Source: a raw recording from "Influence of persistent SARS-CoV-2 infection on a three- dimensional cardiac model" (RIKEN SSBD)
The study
The authors build cardiac microtissues, 3D sheets of cardiomyocytes, vascular endothelial cells and mural cells differentiated from human iPS cells (line 201B6) and kept in rocking culture. Persistently SARS-CoV-2-infected and uninfected (mock) tissues were filmed for about a minute before, and again after, 18 h of hypoxia (<0.1% oxygen) followed by 48 h in normal oxygen, a model of ischaemia-reperfusion. The collection was made to assess beat rate and contractile motion, with one recording per condition.

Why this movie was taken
It is a separate short example of the tissue model. Its infection status and culture age are not stated, and no pacing or stimulus is recorded. It is a single view of living tissue, apparently by transmitted light (inferred from appearance), with no fluorescent label, so grey levels do not identify cell types. There are 231 frames, 0.070 s apart, from 0 to 16.1 s. The scale is unknown. The 2448x1920 colour video was converted to grey, shrunk to 572x448 and given one fixed contrast, so fine detail is reduced. The source is lossy-compressed: a slight field-wide jump in fine texture every 10 frames is inferred to be an artefact. No structure in the frames is labelled.

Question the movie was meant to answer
Does the tissue move during the recording, and if so where, how much and with what timing?

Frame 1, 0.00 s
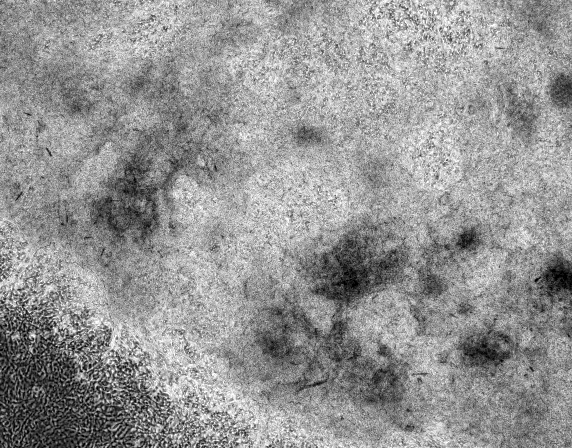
This is a cardiac microtissue, a sheet of human iPS-derived cardiomyocytes, endothelial cells and mural cells. Only the cardiomyocytes drive a beat; the vascular cells and matrix are pulled along and add elastic load. In comparable tissues, immature cardiomyocytes often fire without pacing. Depolarisation opens L-type calcium channels, calcium entry and store release engage the sarcomeres, and calcium removal lets the muscle relax. Gap junctions pass the excitation between cells, so a well-coupled sheet shortens almost as one, whereas poor coupling or non-muscle areas leave parts still or out of step. The recording asks whether this tissue moves, where, how far and how regularly, with displacement as an indirect readout of excitation and contraction.

At the start the tissue is a continuous but uneven layer. Diffuse patches that pass less light are probably thicker or denser cell aggregates, though pigment, debris or dead cells could look similar, and they offer landmarks for tracking movement. A coarsely textured, darker zone at one corner, bordered by a brighter band, may be the sheet's margin or a region at another depth. Individual cells and sarcomeres are not resolved, and one frame cannot show whether the muscle is resting or contracted, or whether the tissue is infected.

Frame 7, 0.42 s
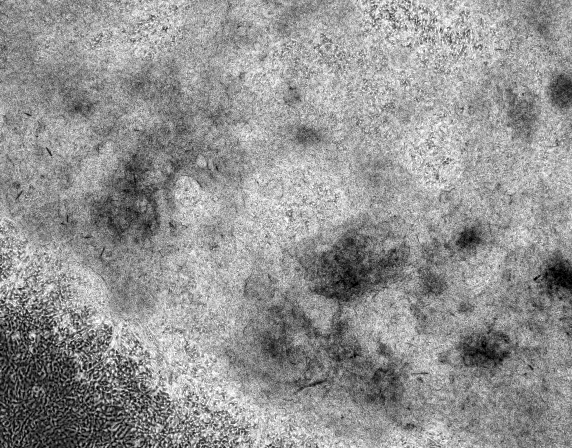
The sheet begins a contraction, and the cardiomyocytes of the upper centre shorten first. The tissue rests until about 0.14 s. By 0.21 s the area around the small upper-centre body is drawing together, and by 0.35 s it covers about 2.4% less area. Its neighbours are pulled toward it by up to about 0.3% of the field's width. Convergence from several sides means active shortening, so this is a beat and not a relaxation. Calcium-triggered cross-bridge cycling would act this fast.

The lower half is at first stretched slightly, by about 0.4%. It then moves up and is starting to shorten by 0.42 s, roughly 0.15 s behind the upper centre. Later activation would produce this, although passive pull and local stiffness could contribute.

The small body also darkens and the rounded pale structure gains a crisper outline, so local compaction or some movement through the depth probably accompanies the in-plane pull. The coarse corner zone stays still, which argues against stage movement. It is probably uncoupled, non-muscle or outside the sheet.

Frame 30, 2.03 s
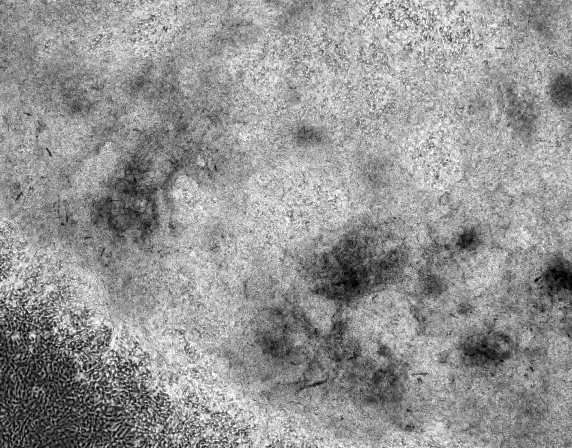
The tissue finishes its contraction in sequence, relaxes and then rests. The upper centre, which shortened first, also lets go first: its small dense body pales from about 0.5 s and the area has regained its size by 0.63 s. The lower half is then at its shortest, so as the upper muscle releases, the tissue above is drawn down while the lower tissue is held up. The lower half recovers by about 0.8 s. The pale rounded structure loses its crisp outline and the lower-right ring reappears as the whole sheet returns.

Relaxation probably follows calcium removal by SERCA and sodium-calcium exchange, with the stretched matrix and non-muscle cells recoiling elastically. The landmarks return to their original places, as expected of an elastic, attached sheet.

From about 0.9 to 2.03 s the sheet holds still. A small sharpening near 1.33 s coincides with a compression refresh and is not slow relaxation. This looks like diastole, with the next spontaneous depolarisation not yet at threshold. The interval so far exceeds 1.8 s, but one beat cannot show whether the rhythm is regular.

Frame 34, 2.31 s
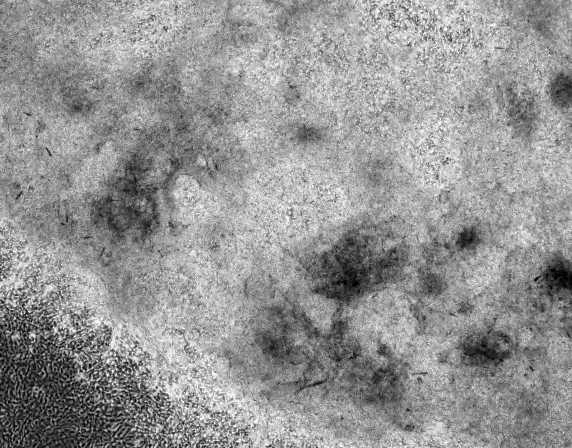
The tissue begins a second beat, so the muscle is probably firing spontaneously and repeatedly, with no pacing recorded. It rests until about 2.17 s. The upper centre is already drawing together at 2.24 s and has lost about 2% of its area by 2.31 s, as the small dense body darkens and the pale rounded structure starts to change. The lower half is stretched by about 0.4% and the lower-right ring is still nearly in its resting form.

This is the order seen in the first beat, upper centre first, with the corner zone again still. In other hearts, early-activated wall likewise shortens while later-activated wall is not yet contracting (PMC10716988). The same site probably leads both beats.

From the first onset to this one is about 2.05 s, or 29 beats per minute. Automaticity in human iPS-derived cardiomyocytes has been attributed to coupled calcium and membrane clocks (PMC13466060), which could set the pause. One interval cannot establish regularity, and movement alone does not map the electrical wave.

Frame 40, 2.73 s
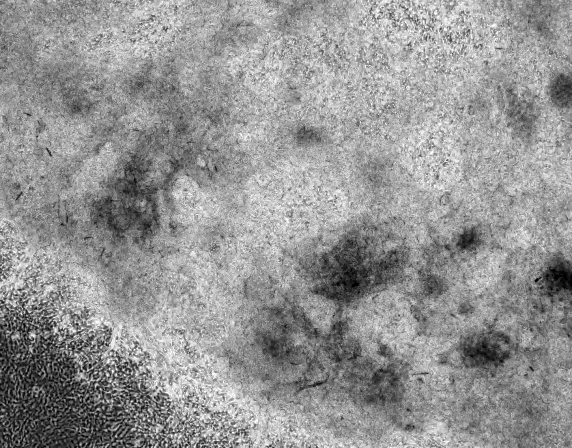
The tissue carries its second contraction from the upper centre to the lower half, and is well into relaxation by 2.73 s. The upper centre is most compact near 2.38 s, at about 2.4% less area, stays shortened to about 2.52 s and lets go by 2.6 s, when its small dense body fades. The lower half goes from stretched to shortened from about 2.45 s, peaks near 2.6 s and has mostly recovered by 2.73 s. The lower-right ring is least clear near 2.5–2.6 s, then becomes rounder.

The upper muscle is therefore releasing while the lower muscle still pulls, as would happen if excitation reached the lower half later and each region's calcium rose and fell on its own schedule. Different stiffness or attachment could add to the delay.

The amplitude matches the first beat and the corner zone stays still, which supports an elastic return. Most of the cycle takes about 0.55 s. Release is not clearly slower than onset, so the sheet's movement does not by itself show slow calcium removal. Relaxation may not yet be complete.

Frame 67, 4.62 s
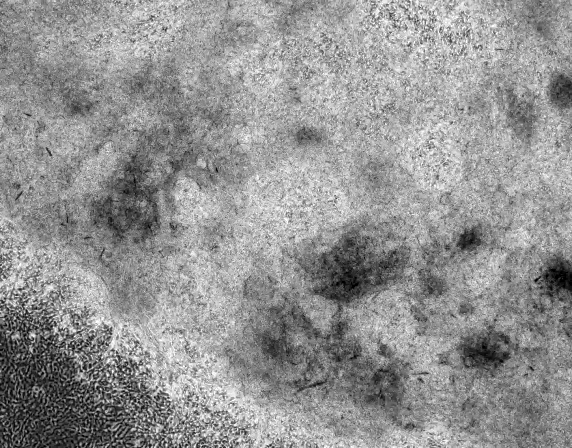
The tissue finishes relaxing, rests, then contracts a third time. By about 2.9 s the sheet is still, and it remains so to 4.13 s, with the lower-right ring clear and the small upper-centre body faint. The second relaxation therefore completed and diastole again lasts more than a second.

The third onset falls between 4.13 and 4.20 s. The upper centre leads again, and by 4.34 s it has drawn in by about 2.4% of its area, with the small dense body distinct. By 4.62 s this region has already let go and the body has paled, while the lower half is still shortened and the ring still soft. Calcium is probably being cleared in the upper muscle while cross-bridges still hold below.

The second interval is about 1.95 s, close to the first, which supports a fairly regular spontaneous rhythm near 30 beats per minute. The repeated upper-centre lead suggests that excitation starts there or enters the field there, though movement cannot locate the pacemaking cells. The corner zone stays still.

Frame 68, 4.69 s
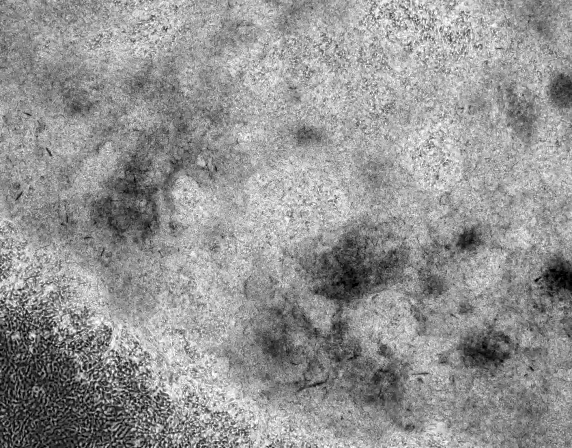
The tissue completes most of its third relaxation in this single 0.07 s step. At 4.62 s the lower half is still shortened by about 0.6% and the upper tissue is still drawn toward mid-sheet. By 4.69 s the lower shortening has nearly gone and about three quarters of the displacement has been recovered. The small upper-centre body had already paled and hardly changes, while the lower-right ring moves back toward its resting form.

The last active muscle, in the lower half, is therefore letting go. Cytosolic calcium is probably falling and cross-bridges detaching there, so the matrix and non-muscle cells recoil and carry the upper tissue back with them. The step is larger than at this stage of the second beat, so an uneven frame interval or compression may exaggerate its abruptness. The tissue shows no sign of a new contraction, the coarse corner zone remains still, and a small displacement is left to recover.

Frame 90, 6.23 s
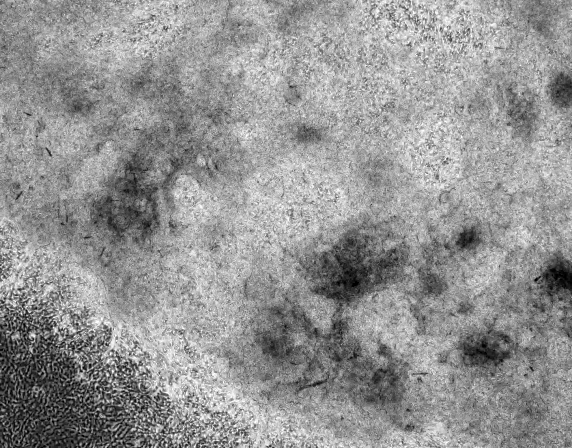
The tissue completes its third relaxation, rests through diastole and then begins a fourth spontaneous contraction. Little changes from about 4.9 to 6.09 s, with the small upper-centre body faint and the lower-right ring clear. The muscle again pauses for more than a second, probably while pacemaking cardiomyocytes drift back toward threshold.

The fourth onset falls between 6.09 and 6.16 s. By 6.23 s the upper centre has drawn in by about 1.8% of its area, and the small body has darkened. The lower half is stretched by about 0.4% and the ring has only begun to change. The beat is therefore still building: the upper muscle pulls, while the lower muscle has not yet shortened. The corner zone stays still.

Three cycles since the first onset average about 2.0 s, or 30 beats per minute, and individual intervals differ by only about 0.1 s. That strengthens the case for a steady rhythm driven from one site.

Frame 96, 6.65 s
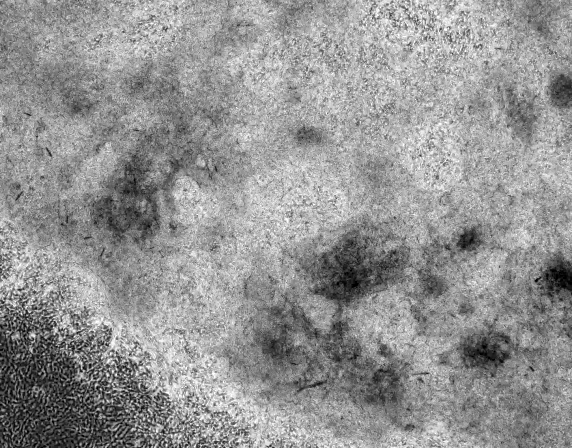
The tissue builds its fourth contraction to a peak, then relaxes through most of its return. The upper centre is most compact at about 6.30 s, at 2.3% less area, so it was still shortening at 6.23 s. Its small body stays distinct to about 6.44 s, fades from 6.51 s and is pale by 6.65 s. The lower half changes from stretched to shortened at about 6.30 s, is shortest near 6.44–6.51 s and has largely recovered by 6.65 s, when the lower-right ring is becoming clearer.

The contraction again passes from the upper centre to the lower half, and the upper muscle releases while the lower still pulls. Cross-bridges are probably detaching in that order as cytosolic calcium is cleared, with elastic matrix and non-muscle cells helping to restore the sheet. The corner zone stays still.

Upper-centre release begins about 3.9 s after it did in the second beat, two cycles earlier, giving about 1.95 s per cycle. Contraction duration is therefore similar between these beats, although full rest is not yet established.

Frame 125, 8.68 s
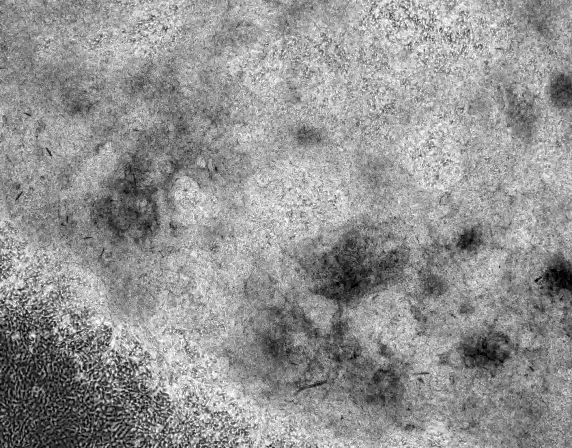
The tissue finishes its fourth relaxation, rests, then produces a fifth spontaneous contraction that is already reversing by the end of the interval. From about 7.0 to 8.12 s the sheet barely changes, with the lower-right ring clear and the small upper-centre body faint, so diastole again lasts more than a second.

The fifth onset falls between 8.12 and 8.19 s. The upper centre draws in by about 2.4% of its area by 8.33–8.40 s and has let go by 8.61 s, while the lower half is shortest near 8.54 s. At 8.68 s the small body has faded, but the lower half is still slightly shortened, the ring is less crisp than at rest and the pale rounded structure keeps a sharp outline. Some calcium is probably still being cleared below while the matrix recoils.

Four cycles since the first onset average about 2.01 s, near 30 beats per minute, as expected if the same pacemaking cardiomyocytes keep driving the sheet. The amplitude and order match the earlier beats and the corner zone stays still, with no sign of weakening or drift.

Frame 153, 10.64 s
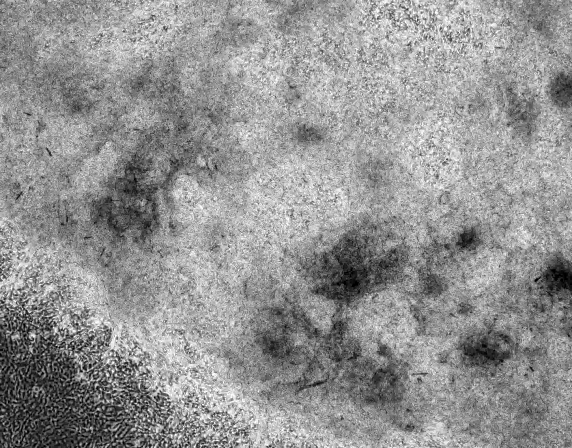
The tissue finishes its fifth relaxation, stays at rest longer than its earlier rhythm predicted, and then begins a late sixth contraction. By about 9.0 s the lower-right ring is crisp again and the pale rounded structure has lost its sharp edge, so calcium has probably been cleared and the matrix has recoiled. The sheet holds this resting form to 10.57 s.

At 10.64 s the beat has started: the upper centre has drawn in by about 1.1% of its area and its small body is darker, while the lower half is slightly stretched and the ring unchanged. The upper centre therefore leads this beat too.

The interval since the fifth onset is about 2.4 s, against about 2.0 s before, so a beat expected near 10.2 s came roughly 0.4 s late. No weak or local beat appears in the pause. A failed impulse with the pacemaker keeping time would have left a gap of about 4 s, so late firing is more likely. A brief conduction delay remains possible, and the movie does not show whether infection or injury contributes.

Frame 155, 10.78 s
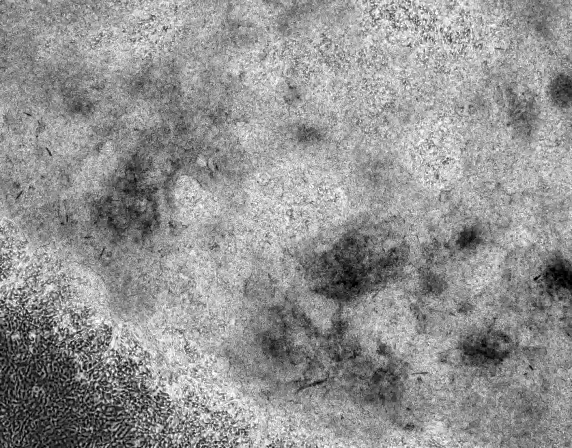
The tissue builds its late sixth contraction. Between 10.64 and 10.78 s the upper centre goes from about 1.1% to 2.4% less area, close to its usual peak, and its small body becomes denser. The pale rounded structure's edge becomes crisper. The lower half is stretched by about 0.4% at 10.71 s, then starts to move up, and the lower-right ring is just beginning to soften at 10.78 s. Calcium is probably still engaging cross-bridges in the lower muscle while the upper centre nears full shortening.

The coarse corner zone stays still, and the order and direction of movement match the earlier beats. The excitation has therefore probably followed its usual route from its usual side. That gives no support to a different group of cardiomyocytes having taken over for this beat, though a change outside the field cannot be excluded. Delayed firing at the usual site, perhaps because diastolic depolarisation slowed, fits best. The cause is not visible here.

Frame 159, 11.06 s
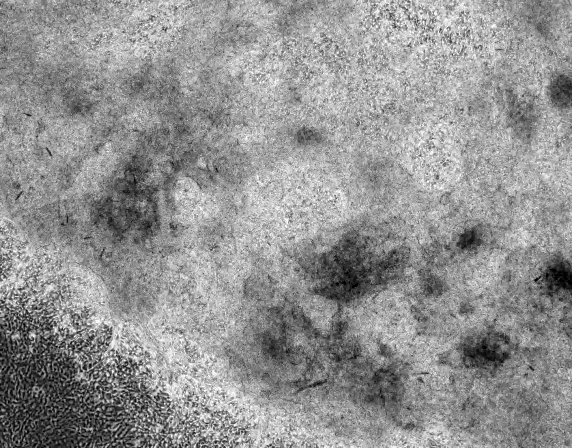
The tissue hands its late sixth contraction over from the upper centre to the lower half. The upper centre is still about 2% compacted at 10.85–10.92 s, when its small body is darkest. It releases from about 10.99 s and has almost regained its area by 11.06 s, when the body has paled. Over the same time the lower half shortens steadily and reaches about 0.7% less area at 11.06 s, with the ring still soft and the pale rounded structure's edge still crisp.

Cytosolic calcium is probably falling in the upper muscle while cross-bridges still cycle below. As the upper muscle goes slack, the lower muscle draws it down, which keeps the sheet displaced. The corner zone stays still.

In other heart muscle, a longer rest can change how much stored calcium is released. Here the upper centre reaches the same 2.4% compaction as before and keeps it for a similar time, about 0.4 s. The long pause thus brings no visible change in the contraction, although force and calcium are not measured.

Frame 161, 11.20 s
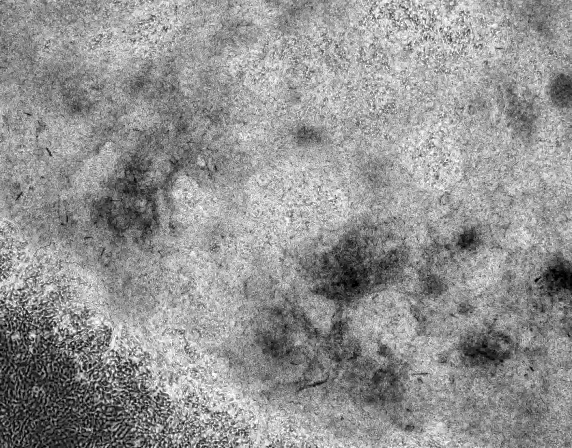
The tissue completes most of its sixth relaxation. The upper centre had already released by 11.06 s; now the lower half follows, from about 0.7% shortened at 11.06 s to 0.4% at 11.13 s and nearly none at 11.20 s. The pale rounded structure loses its crisp outline and the lower-right ring becomes rounder and clearer. Cytosolic calcium is probably falling there as SERCA and sodium-calcium exchange clear it, so cross-bridges detach and the stretched matrix recoils.

The 11.20 s frame is close to a periodic compression refresh, so its fine-grain change is unreliable, but the return of displaced tissue is already under way in the frame before it. The coarse corner zone stays in place.

The sheet is close to rest about 0.6 s after onset, much as in the earlier beats. The long pause therefore did not measurably prolong the contraction. The late beat differs in when it started, not in how the muscle shortened or let go.

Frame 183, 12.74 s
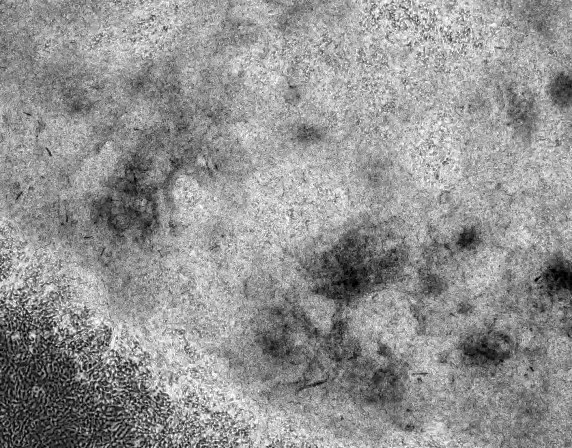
The tissue rests for well over a second after its sixth beat and then begins a seventh contraction. The sheet changes very little from about 11.2 to 12.60 s, with the small upper-centre body faint and the lower-right ring clear. The onset falls between 12.60 and 12.67 s. By 12.74 s the upper centre has drawn in by about 1.7% of its area and its body is darker, while the lower half is stretched by about 0.4% and the ring is unchanged. The beat is therefore still building, with the upper centre leading as before, and the coarse corner zone stays still.

The interval since the sixth onset is about 2.07 s, so the usual cycle has returned. A pacemaker that had kept its original schedule should have fired near 12.2 s, but the sheet was still at rest at 12.46 s. The rhythm has therefore restarted from the late beat. A one-off conduction delay would have been followed by a shorter interval, so slowed or reset pacemaking is favoured, though its cause remains unseen.

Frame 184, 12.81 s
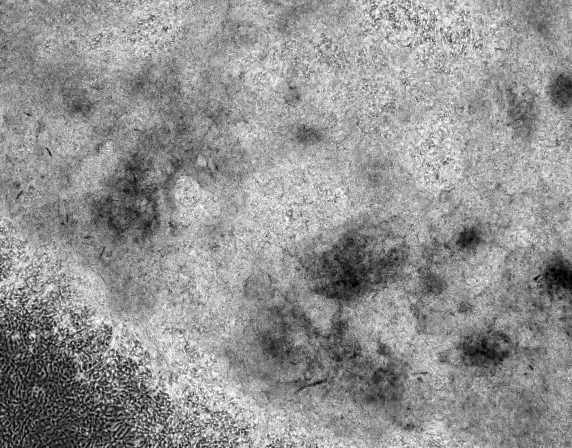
The tissue carries its seventh contraction to near full shortening of the upper centre and into the lower half. In this 0.07 s step the upper centre goes from about 1.7% to 2.3% less area, and the small upper-centre body becomes denser. The lower half stops being stretched and starts to shorten, so its muscle has now begun to pull. The pale rounded structure gains a crisper outline, a faint patch beside the large central aggregate takes on a sharper edge and the lower-right ring loses some of its round form.

Cytosolic calcium is probably still high, so cross-bridges keep forming while the muscle drags its attached matrix and non-muscle cells. Tissue above and below is now being drawn toward mid-sheet. The coarse corner zone stays still, so the deformation follows its usual path. The step is larger than at this stage of most earlier beats, so an uneven frame interval may exaggerate it. Release is not yet visible.

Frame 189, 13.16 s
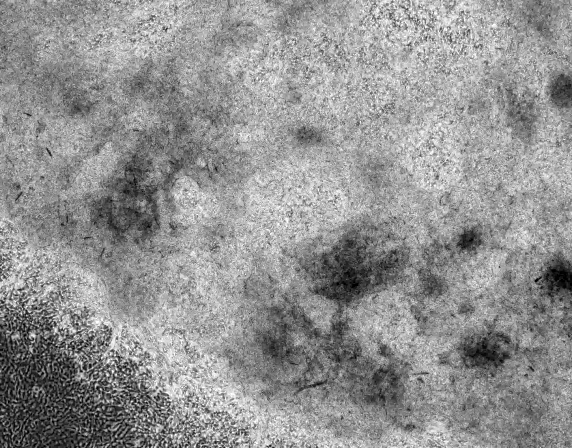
The tissue passes the peak of its seventh contraction and relaxes, with the upper centre well ahead of the lower half. The small upper-centre body stays distinct to 12.88 s, fades from about 12.95 s and is faint by 13.16 s. The upper centre has regained its area by 13.09 s. The lower half is at its shortest only at about 13.02 s and is still about 0.3% shortened at 13.16 s, when the lower-right ring is less distinct than at rest and the pale rounded structure keeps a clear outline.

Calcium is probably cleared from the upper muscle first, as expected if it was activated first, so its cross-bridges detach while the lower muscle still pulls. The slack upper tissue is drawn down before everything recoils. Regional differences in stiffness could add to this, but focal depth alone cannot explain opposite changes in area. The corner zone stays still.

Upper-centre release begins about 2.0 s after it did in the sixth beat, so this contraction lasted about as long as the last. Relaxation is not yet complete.

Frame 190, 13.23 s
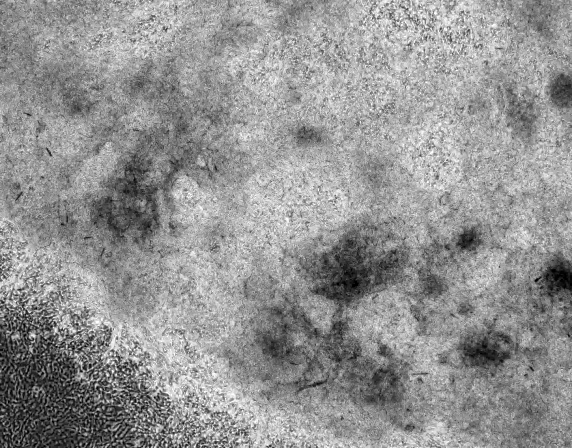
The tissue continues to relax from its seventh beat, and the lower half now catches up with the upper centre. In this 0.07 s step the lower shortening falls from about 0.3% to 0.1%, and more than half of the displacement left in the sheet is recovered. The lower-right ring becomes rounder and clearer and the pale rounded structure loses some of its crisp edge, both toward their resting form. The small upper-centre body, already faint, hardly changes, because that muscle had let go earlier. This supports the uneven return suggested in the last note.

Calcium is probably nearly cleared and few cross-bridges remain attached, so elastic recoil of matrix and non-muscle cells may drive much of this last movement. The coarse corner zone stays still. Some fine grain and small flecks also sharpen, which may be partly compression, and a small displacement remains, so full rest is not yet established.

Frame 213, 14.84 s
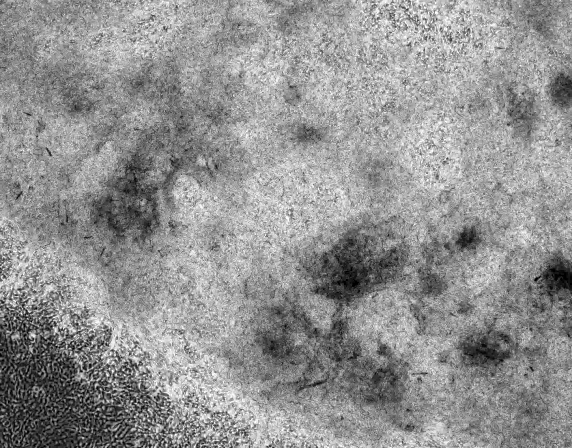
The tissue finishes its seventh relaxation, rests for well over a second and begins an eighth spontaneous contraction. The sheet is at rest by about 13.30 s and barely changes to 14.70 s. The onset falls between 14.70 and 14.77 s. By 14.84 s the upper centre has drawn in by about 1.9% of its area and its small body is compact and distinct. The lower half is stretched by about 0.4% and the lower-right ring keeps its resting form, so the beat is still building and the lower muscle has not yet shortened. The corner zone stays still.

The two cycles since the late sixth beat are each about 2.07 s, close to the original rate. The original schedule called for a beat near 14.2 s, yet the sheet was at rest from 14.0 to 14.6 s. The pacemaking cardiomyocytes have therefore probably kept a reset rhythm, with the long pause so far a single event. Excitation again seems to start in, or enter through, the upper centre.

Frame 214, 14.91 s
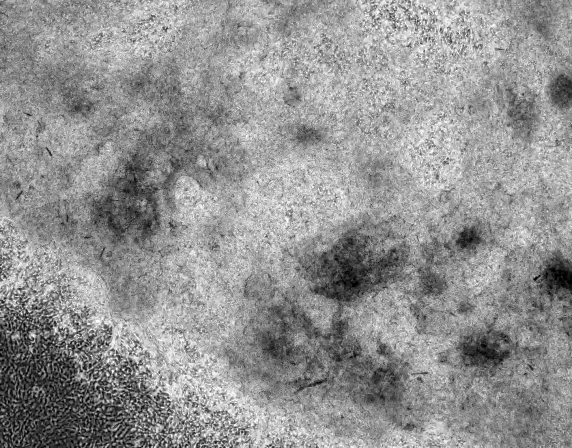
The tissue brings the upper centre to its peak in the eighth contraction and recruits the lower half. In this 0.07 s step the upper centre goes from about 1.9% to 2.3% less area, while the lower half turns from slightly stretched to slightly shortened. The pale rounded structure gains a crisper outline, the faint patch beside the large central aggregate takes on a clear curved edge and the lower-right ring begins to soften. The small upper-centre body darkens only a little further.

Cytosolic calcium is probably now high across the sheet, so upper and lower muscle pull at once and tissue between them is drawn together. The corner zone stays still.

The patch gained its edge at the same stage of the seventh beat, between 12.74 and 12.81 s, so the cycle is again about 2.1 s. The step from stretch to shortening in the lower half also repeats, which suggests that the delay between regions is a stable property of this tissue. Release is not yet visible.

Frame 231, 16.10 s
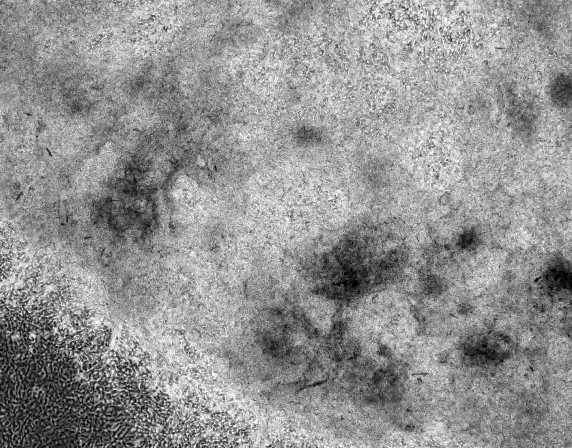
The tissue releases its eighth contraction and settles into diastole, where the recording ends. By 15.12 s the upper centre has let go of most of its shortening and its small body has paled. The lower half is then at its shortest, and the pale rounded structure and the patch beside the large central aggregate keep their edges. These soften by 15.33 s, as the lower half lengthens and the lower-right ring clears, and little changes after 15.40 s. The uneven return therefore repeats, as expected if the upper centre is activated first. Calcium has probably been cleared and the matrix has recoiled.

No ninth beat appears by 16.10 s, but at the usual cycle none is due until about 16.8 s, so this rest is not another pause.

Overall, the cardiomyocytes beat eight times, about 29 per minute, with one late beat. Each contraction begins in the upper centre and reaches the lower edge about 0.15 s later, moving tissue by up to about 0.4% of the field's width. The corner zone stays still. Force, calcium and infection status remain unknown.

